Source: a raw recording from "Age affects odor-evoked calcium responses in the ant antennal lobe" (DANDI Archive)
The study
The authors image calcium in the antennal lobe of living clonal raider ants (Ooceraea biroi) given general odorants, alarm pheromones or paraffin oil solvent, to ask whether odour coding differs between young, nurse-like and older, forager-like workers.

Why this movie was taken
It is one of many recordings across ages, odours and concentrations (3% or 48%), not chosen for what it shows. This is a 20-day-old worker (young group) given 48% 3-hexanone, a general odorant, triggered from 2.4 to 7.4 s. GCaMP6s, in Orco-positive olfactory sensory axons in the glomeruli, brightens when calcium rises. Right antennal lobe; up is lateral, right anterior, though the picture may be rotated or mirrored. Top row: mean of 4 planes 25-70 µm deep; bottom: 4 planes 85-130 µm deep, with separate contrast. Left: fluorescence. Right: change from the mean of the first 3 volumes (dark grey none, brighter a rise, black a fall). 40 volumes, 1.21 s apart, 0 to 47.18 s; 0.385 µm per pixel. Only 8 of 33 planes are used, so some glomeruli are missed. Planes are aligned in x and y only; depth shifts can cause flicker or mottling, and bleaching slow dimming.

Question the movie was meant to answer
Does calcium in the sensory axons change around the 3-hexanone stimulus in this young ant, and if so where, when and for how long?

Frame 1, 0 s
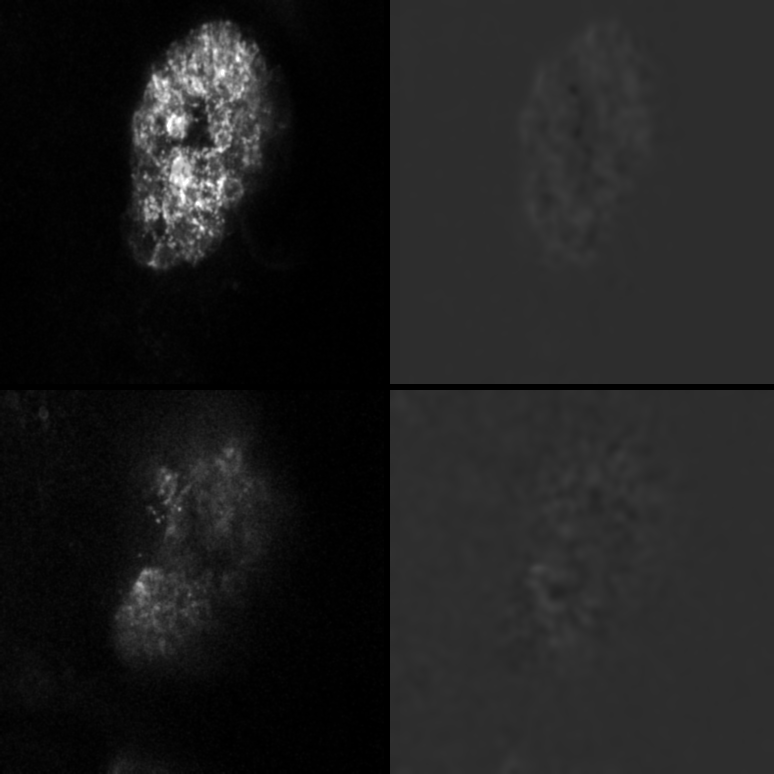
The antennal lobe is the ant's first relay for smell, and here it is at rest, before the odour arrives. Olfactory sensory neurons in the antenna typically pair one tuned odorant receptor with the co-receptor Orco, and from other work, axons sharing a receptor converge on the same glomerulus; this species has about 500. When an odorant opens these receptor channels, spikes travel to the axon terminals, where calcium enters and drives transmitter release onto projection neurons and local interneurons. GCaMP6s reports that presynaptic calcium, so it shows the input to the lobe rather than its output.

In the shallow planes the labelled axons fill tightly packed glomeruli, a few brighter than their neighbours near an unlabelled gap that may be a non-Orco glomerulus, a tract or other tissue. Deeper, dimmer terminals form two main territories. Resting brightness mixes sensor amount, axon density and basal calcium, so the bright glomeruli need not be more active.

The change maps are nearly flat, as expected for a volume that is part of its own baseline. The weak arc in the deeper territory is probably slight movement or noise. The test is whether 3-hexanone, from 2.4 s, recruits few glomeruli or many, and how long their calcium stays raised.

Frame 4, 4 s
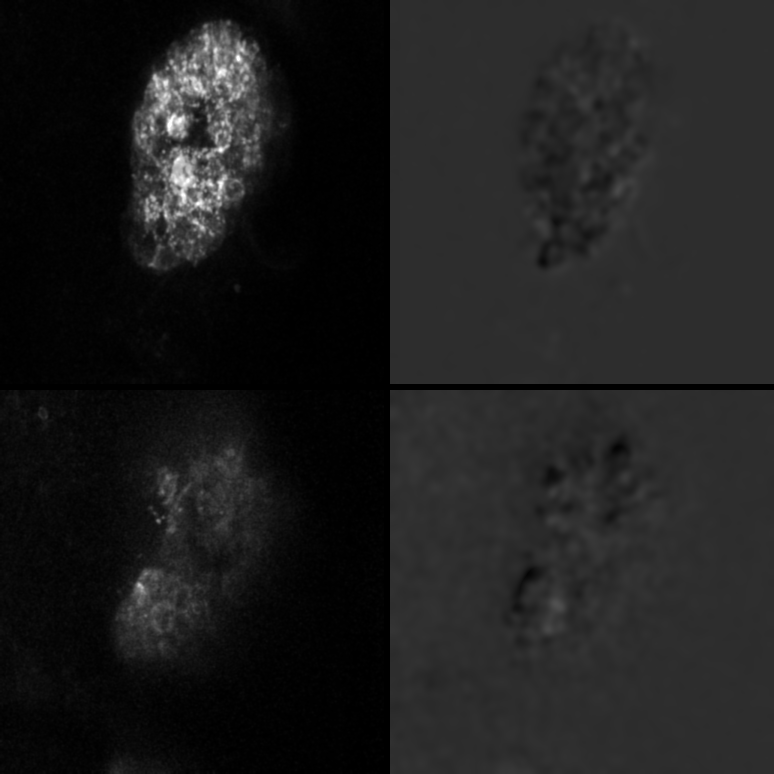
The sensory axons show no clear odour response yet, about 1.2 s after the trigger. The lobe stayed near baseline through 2 s. At 3.6 s (labelled 4 s), small falls are scattered across the shallow glomeruli, strongest at one end, while the deeper territories show falls along their bright edges. One patch in the lower deep territory brightens, but it lies beside a dark arc, and rounded glomerular outlines show there that were less distinct before. Paired gains and losses like these probably mean the brain shifted slightly in depth, bringing different terminals into the planes; the ant may have moved, perhaps at the puff.

Real falls are possible, since in other insects local interneurons can inhibit sensory terminals and some odorants suppress receptor firing. A calcium rise, though, should fill a whole glomerulus and persist. The odour may also still be reaching the antenna, so the brightening patch is only a candidate.

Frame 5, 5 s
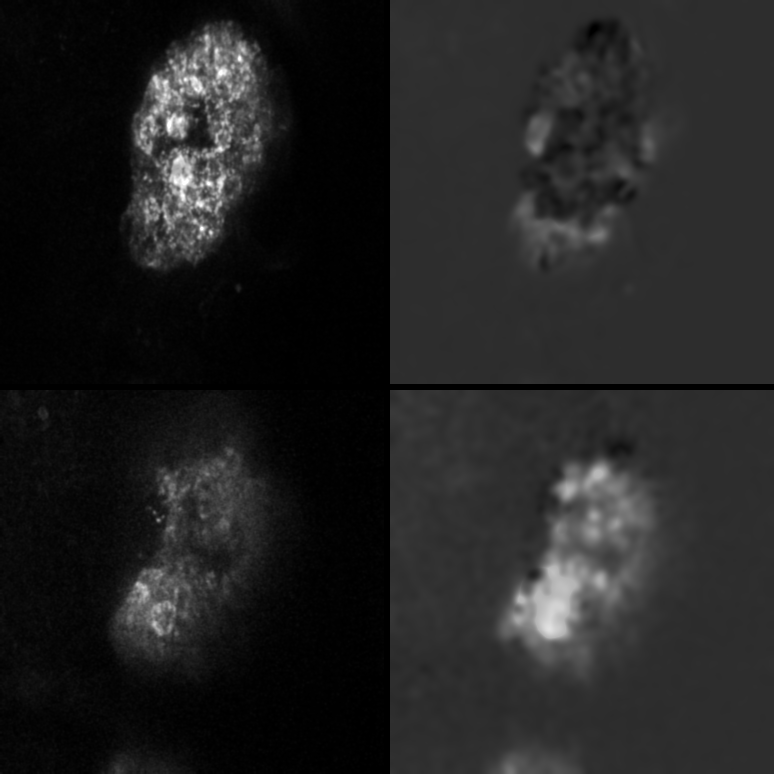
Sensory axons now respond to 3-hexanone, about 2.4 s after the trigger. One rounded glomerulus in the lower deep territory, faintly outlined at 3.6 s, brightens in place at 4.8 s to about 2.4 times its resting level, and its neighbours rise with it. This strengthens the earlier candidate patch: receptor neurons sharing a tuned receptor are probably firing, letting calcium into their terminals. In the shallow planes, one glomerulus on the edge near the unlabelled gap also brightens as a compact oval, and a band rises near the lower end.

The weaker rise across nearly all the deep planes, about half above rest on average, is probably calcium too. The shallow terminals keep almost the same texture and overall brightness, with falls limited to patches, so no large depth shift is carrying brighter tissue into the deep planes. In a paraffin-oil trial of this ant the deep terminals did not rise, whereas another 3-hexanone trial lit the same rounded glomerulus within the same broad recruitment. This strong dose probably drives many receptor types. Tissue outside the lobe brightens as well, and may be responding too.

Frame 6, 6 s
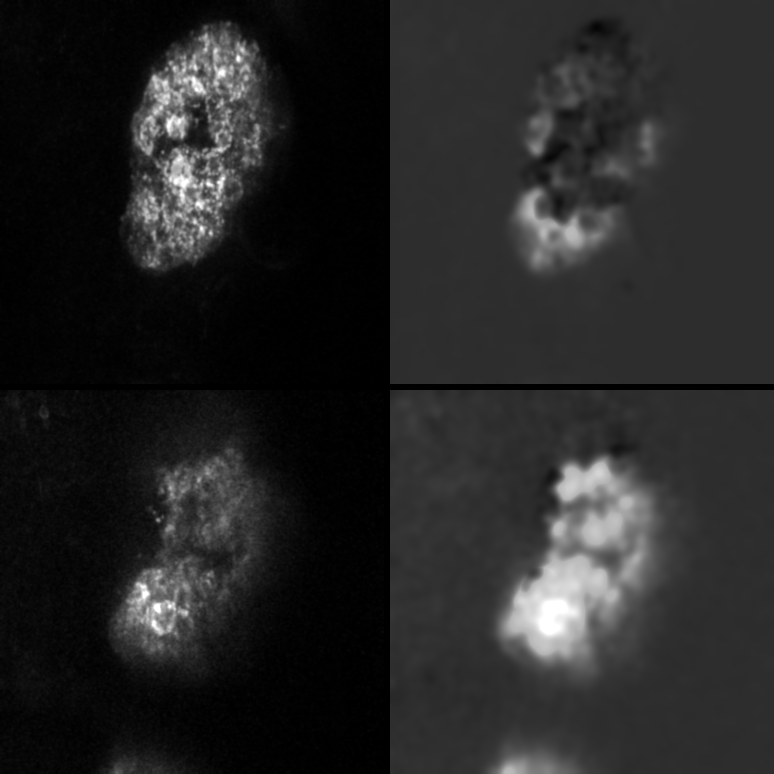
The sensory axons' odour response strengthens, about 3.6 s after the trigger with the odour valve still open. The rounded glomerulus in the lower deep territory brightens again in the same place, to nearly four times its resting level, while its outline and its neighbours' barely move. That argues for calcium building up in its terminals as their receptor neurons keep firing, though GCaMP6s also integrates slowly. Its signal is strongest in a rim; in honeybees, labelled sensory axons are mainly restricted to the outer regions of glomeruli (PMC4148592), so similar wiring may explain it.

Shallow terminals at the lower end also rise further, and the oval glomerulus near the gap stays raised. The upper deep territory strengthens in clusters, so recruitment is broad, but blur between neighbours prevents counting glomeruli. Patchy central shallow falls persist, from slight displacement or inhibition.

The tissue outside the lobe brightens further in step. It lies on the medial side if the labelled orientation holds, so it is probably the other antennal lobe responding to the same odour; in this ant's paraffin-oil trial it did not brighten.

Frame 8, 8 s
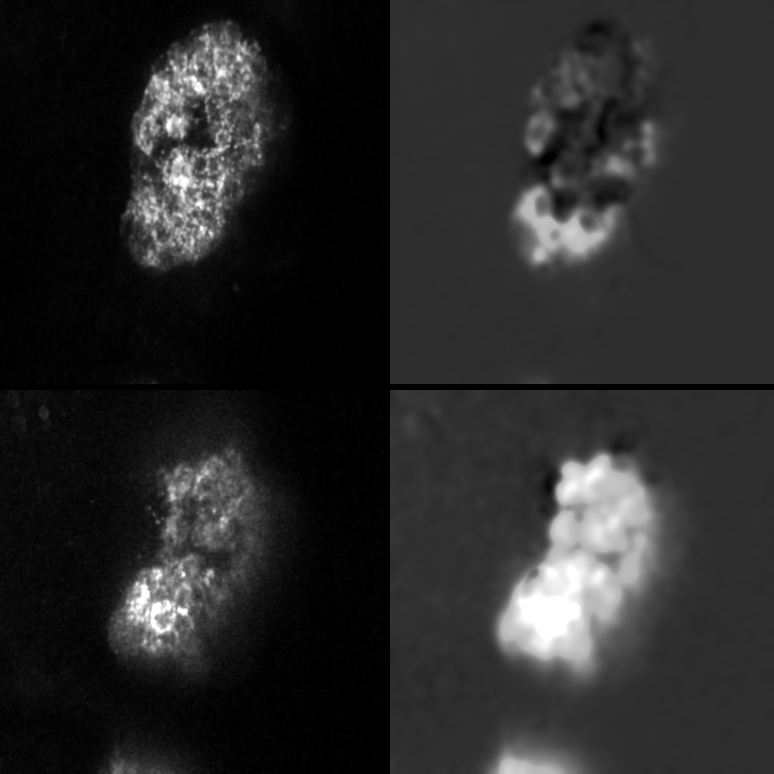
The sensory axons' response is still growing and spreading across the moment the odour valve closes at 7.4 s. At 7.3 s the rounded glomerulus in the lower deep territory gains only a little, but by 8.5 s the terminals around it brighten strongly too, and the upper deep territory rises as several rounded, probably glomerular, units. The deep terminals now reach about 2.6 times their resting brightness; this step is about as large as those at 4.8 and 6 s, so it continues the onset rather than marking a separate response to closure. Because the response began one to two seconds after the trigger, odour probably still surrounds the antenna just after closure; continued firing or slow GCaMP6s could add to the growth.

Outlines stay in place, so calcium entry explains the broad deep rise. 48% 3-hexanone probably drives many receptor types, with weaker-tuned neurons recruited as odour builds up.

Shallow terminals at the lower end also rise, to about twice rest, while patchy central falls persist, from slight displacement or inhibition. Tissue beyond the lobe brightens in step, as the other antennal lobe would.

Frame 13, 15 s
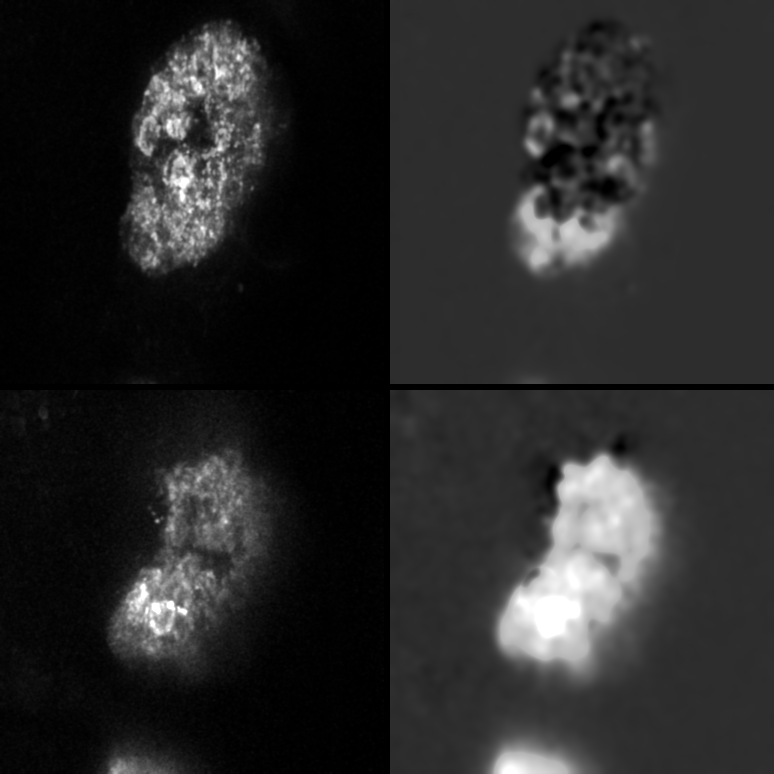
The sensory axons' response goes on rising after the valve closes, reaches a plateau and only then begins to recede. The deep terminals peak at about 10.9 s, roughly 3.5 s after closure, at 2.8 times rest, with the rounded glomerulus near five times its own. By 14.5 s about nine tenths of the rise remains, in both deep territories and around the rounded glomerulus alike, so no group of neurons has yet clearly dropped out. In other neurons GCaMP6s usually decays within a few seconds, so the sensor alone is unlikely to explain this; odour lingering at the antenna or prolonged firing probably does.

The lower shallow terminals remain raised. Central falls deepen and spread after about 12 s as fine mottling between bright rims, with terminal texture changing most at 14.5 s, so a renewed slight depth shift seems likelier than late inhibition.

Tissue beyond the lobe peaks at about 12 s and then starts to fade, only a volume or so behind the deep terminals. That similar course supports the other antenna's input reaching the other antennal lobe.

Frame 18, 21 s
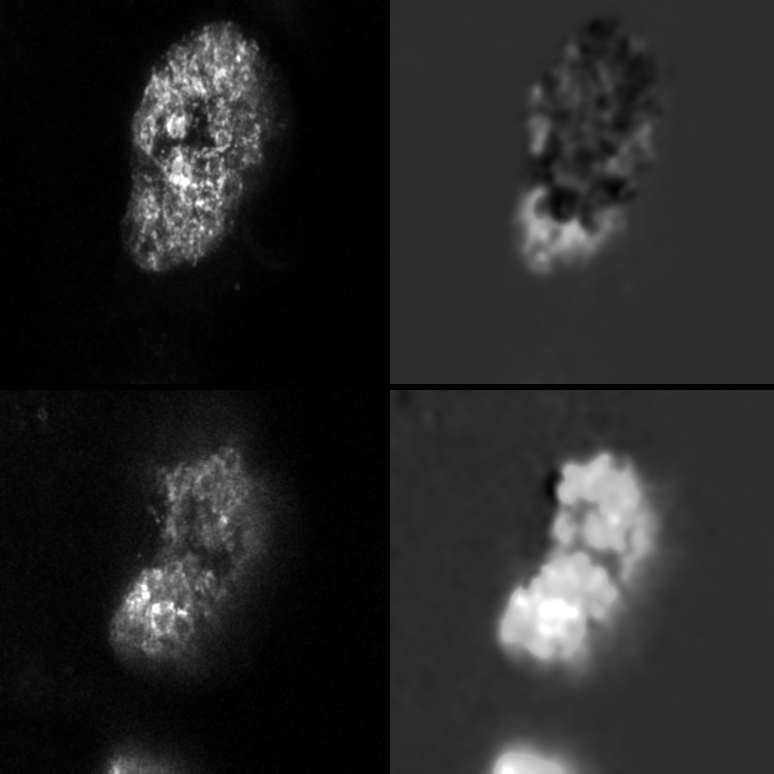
The sensory axons' response keeps receding slowly, but it outlasts the odour pulse by far: at 20.6 s, about 13 s after the valve closed, the deep terminals keep nearly two thirds of their peak rise. As the rise weakens between them, rounded units stand out in the upper deep territory, probably glomeruli that were driven more strongly or whose receptor neurons stay active longer than their neighbours'. In the lower territory, the rounded glomerulus and its nearest terminals remain strongest, still with a weaker centre, again fitting axons concentrated in a glomerular rim. Lingering odour or prolonged receptor firing probably sustains this calcium.

The lower shallow terminals lose part of their rise, while the central falls ease toward baseline. Fading drive and inhibition could do both, but a new dark patch and changed terminal texture at 20.6 s suggest that slight depth shift still contributes. Tissue beyond the lobe fades in the shallow planes and more slowly in the deep ones, keeping roughly to the deep terminals' decline, as the other antennal lobe would.

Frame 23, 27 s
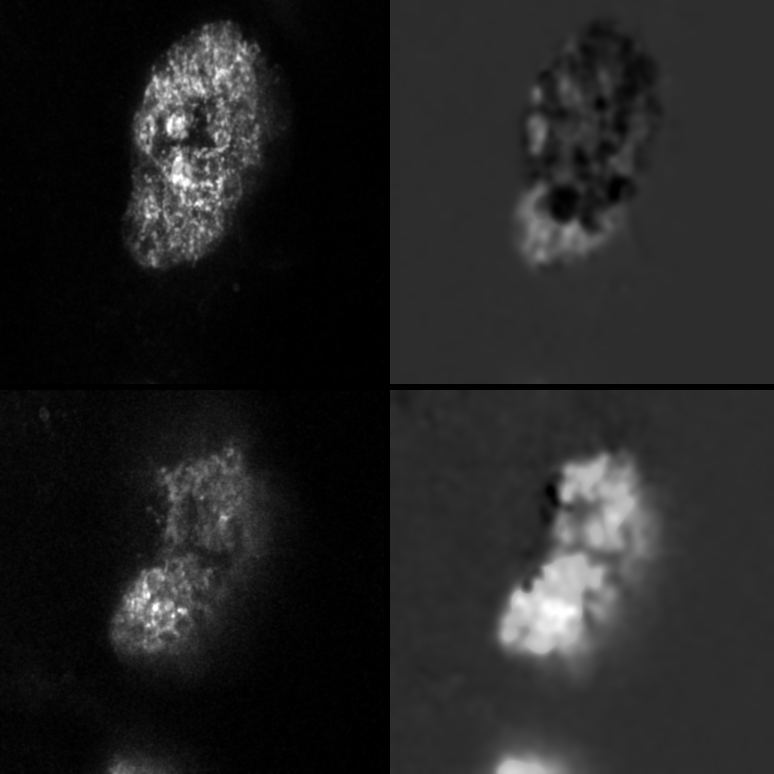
The sensory axons are still returning slowly toward rest, and calcium remains raised about 19 s after the odour valve closed. The deep rise passes half of its peak at about 25 to 27 s. It retreats fairly evenly: the core around the rounded glomerulus keeps about half of its own peak rise and the other deep terminals about two fifths, so the core stands out mainly because it was driven harder, with only a slightly slower decline. Receptor neurons best tuned to 3-hexanone may keep firing a little longer on lingering odour. Another trial of this ant and trials of two other young ants fell to half at 24 to 29 s, so such slow recovery is usual here.

The rounded glomerulus grows dimmer and spottier, but its rim is still brighter than its centre, so it has not left the planes. Small dark notches along the deep lobe's edge suggest minor displacement.

The lower shallow terminals also keep losing signal. The easing of the central falls I reported did not last: two compact dark patches deepen beside them. Their glomerulus-like size allows local inhibition, but slow displacement seems likelier.

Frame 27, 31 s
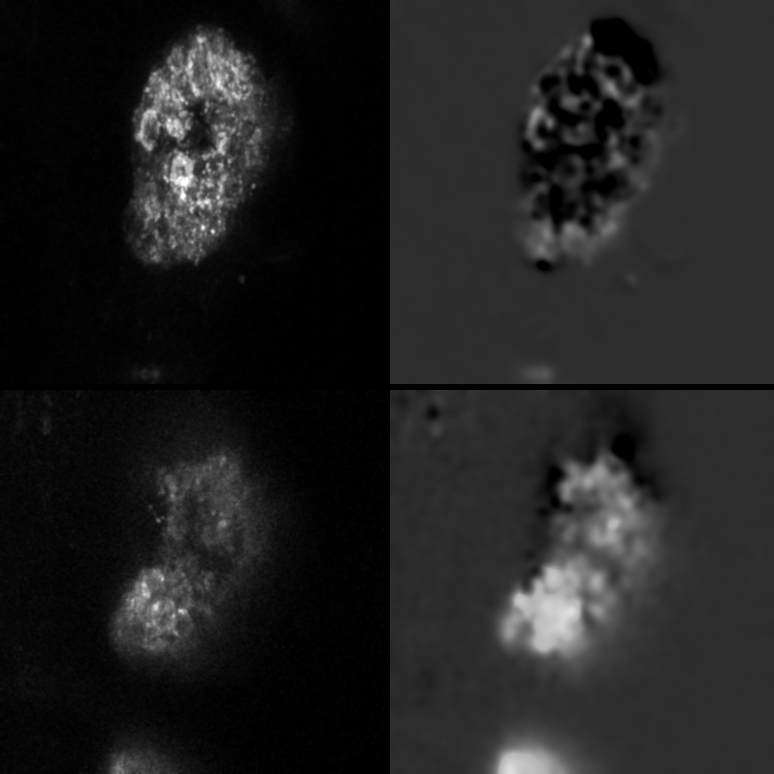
The sensory axons' calcium signal keeps easing through about 30 s, and then a sudden tissue displacement interrupts the readout. Up to then, the glomerular outlines mostly hold while the deep terminals dim to about a third of their peak rise, with the core around the rounded glomerulus keeping slightly more. That fits firing fading as residual odour clears.

A dark spot at the upper deep edge, which had flickered briefly before, returns at 30.2 s. By 31.5 s the shallow lobe's upper end has pulled out of its former place, leaving a large dark patch. Mottling covers the rest, and glomeruli near the unlabelled gap show clearer rings. A whole-brain shift or tilt, probably from the ant moving, explains this better than synchronous inhibition. The tissue beyond the lobe enlarges and reappears in the shallow planes in the same volume, so this late brightening is probably displacement rather than a new response. The persistent deep core, 24 s after valve closure, continues the earlier slow decline and so suggests lingering calcium, but its size in this volume cannot be trusted.

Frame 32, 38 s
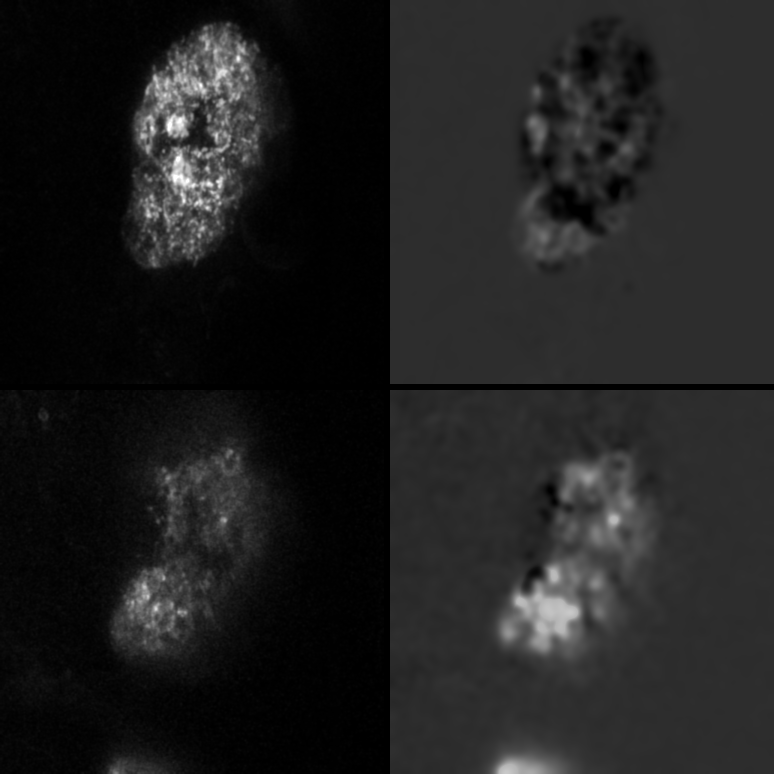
The lobe settles back after its displacement, and the sensory axons resume their slow decline. The shallow upper end is still out of place at 32.7 s, but by 33.9 s most of it has returned, the mottling has weakened, and the tissue beyond the lobe has left the shallow planes. Such abrupt, coordinated recovery supports movement over inhibition. The return is incomplete: a ring of terminals that appeared at the upper deep end stays, probably a glomerulus newly carried into the planes.

The deep terminals then dim gradually, most clearly around the margins, while a shrinking core around the rounded glomerulus remains strongest. Because the core outlasts the main rebound, that displacement alone did not create it; calcium may still be raised 30 s after the valve closed, through lingering odour or prolonged firing, though residual shift prevents measuring it.

Below the gap, shallow dark patches persist and partly merge. Lasting displacement still seems likelier than such prolonged inhibition.

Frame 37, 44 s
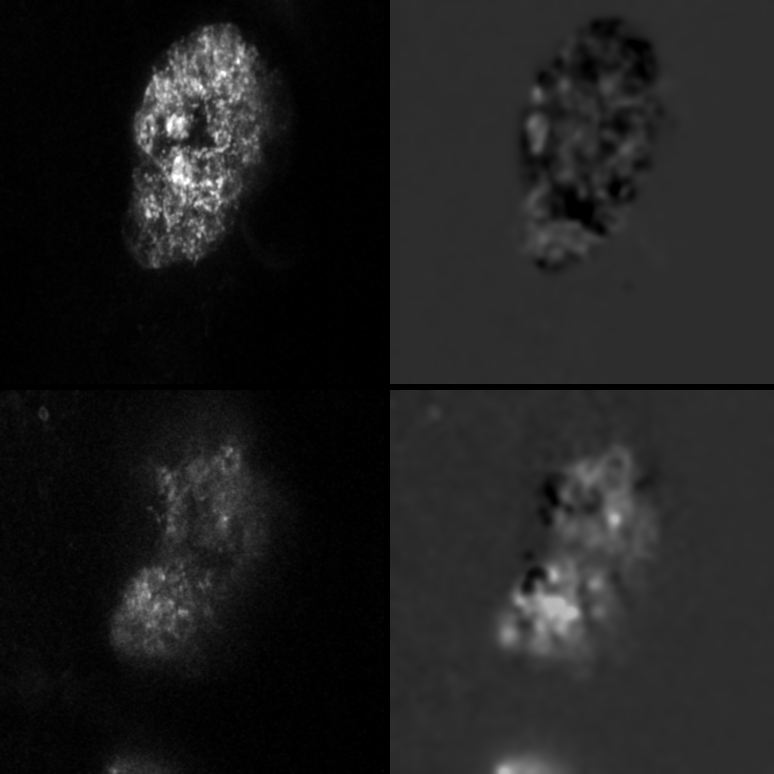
The sensory axons keep edging back toward rest, with no sign of renewed recruitment. By 43.6 s the strong deep core has contracted to a small cluster within the lower territory, and the terminals around it dim gradually, as do those in the upper deep territory and at the lower shallow end. Receptor neurons are probably firing less as residual odour clears, though bleaching would also lower the signal slowly. Bleaching alone cannot leave terminals above baseline, so the core, 36 s after valve closure, still reflects either lingering calcium or terminals displaced into the planes.

Displacement remains a strong rival. The dark hollow in the upper deep territory becomes clearer beside its lasting ring, and the shallow dark patches stay where they were. The oval glomerulus beside the gap, raised since early in the stimulus, fades little, so it may be either a slow responder or a shifted structure. Tissue beyond the lobe dims too, without settling its identity.

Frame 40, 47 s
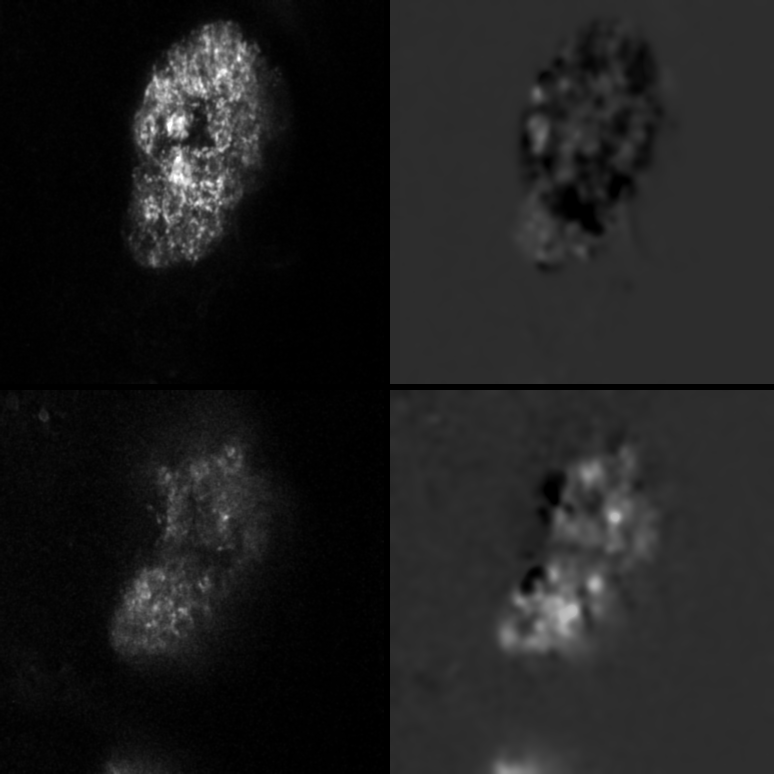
The sensory axons end the recording near rest but not fully back. The deep terminals stay about 20% above baseline, roughly a tenth of their peak rise. The deep core breaks into smaller bright spots as terminals between them dim, and the lower shallow terminals return almost to baseline, so the last calcium is probably still clearing almost 40 s after valve closure.

Displacement still shapes the margins. The upper deep ring I called lasting fades and partly opens, while the dark patch on that territory's edge widens at 47.2 s, as if that glomerulus were leaving the planes. The shallow dark patches persist with no clear recovery.

Overall, 3-hexanone raises calcium in many deep glomeruli from about 4.8 s, up to a peak near 11 s, some 3.5 s after closure, with a decline to half by about 25 to 27 s. A paraffin-oil trial of this ant showed no such deep rise, so odour rather than the puff probably drives it. Movement leaves the exact end of the response and the shallow falls unresolved.

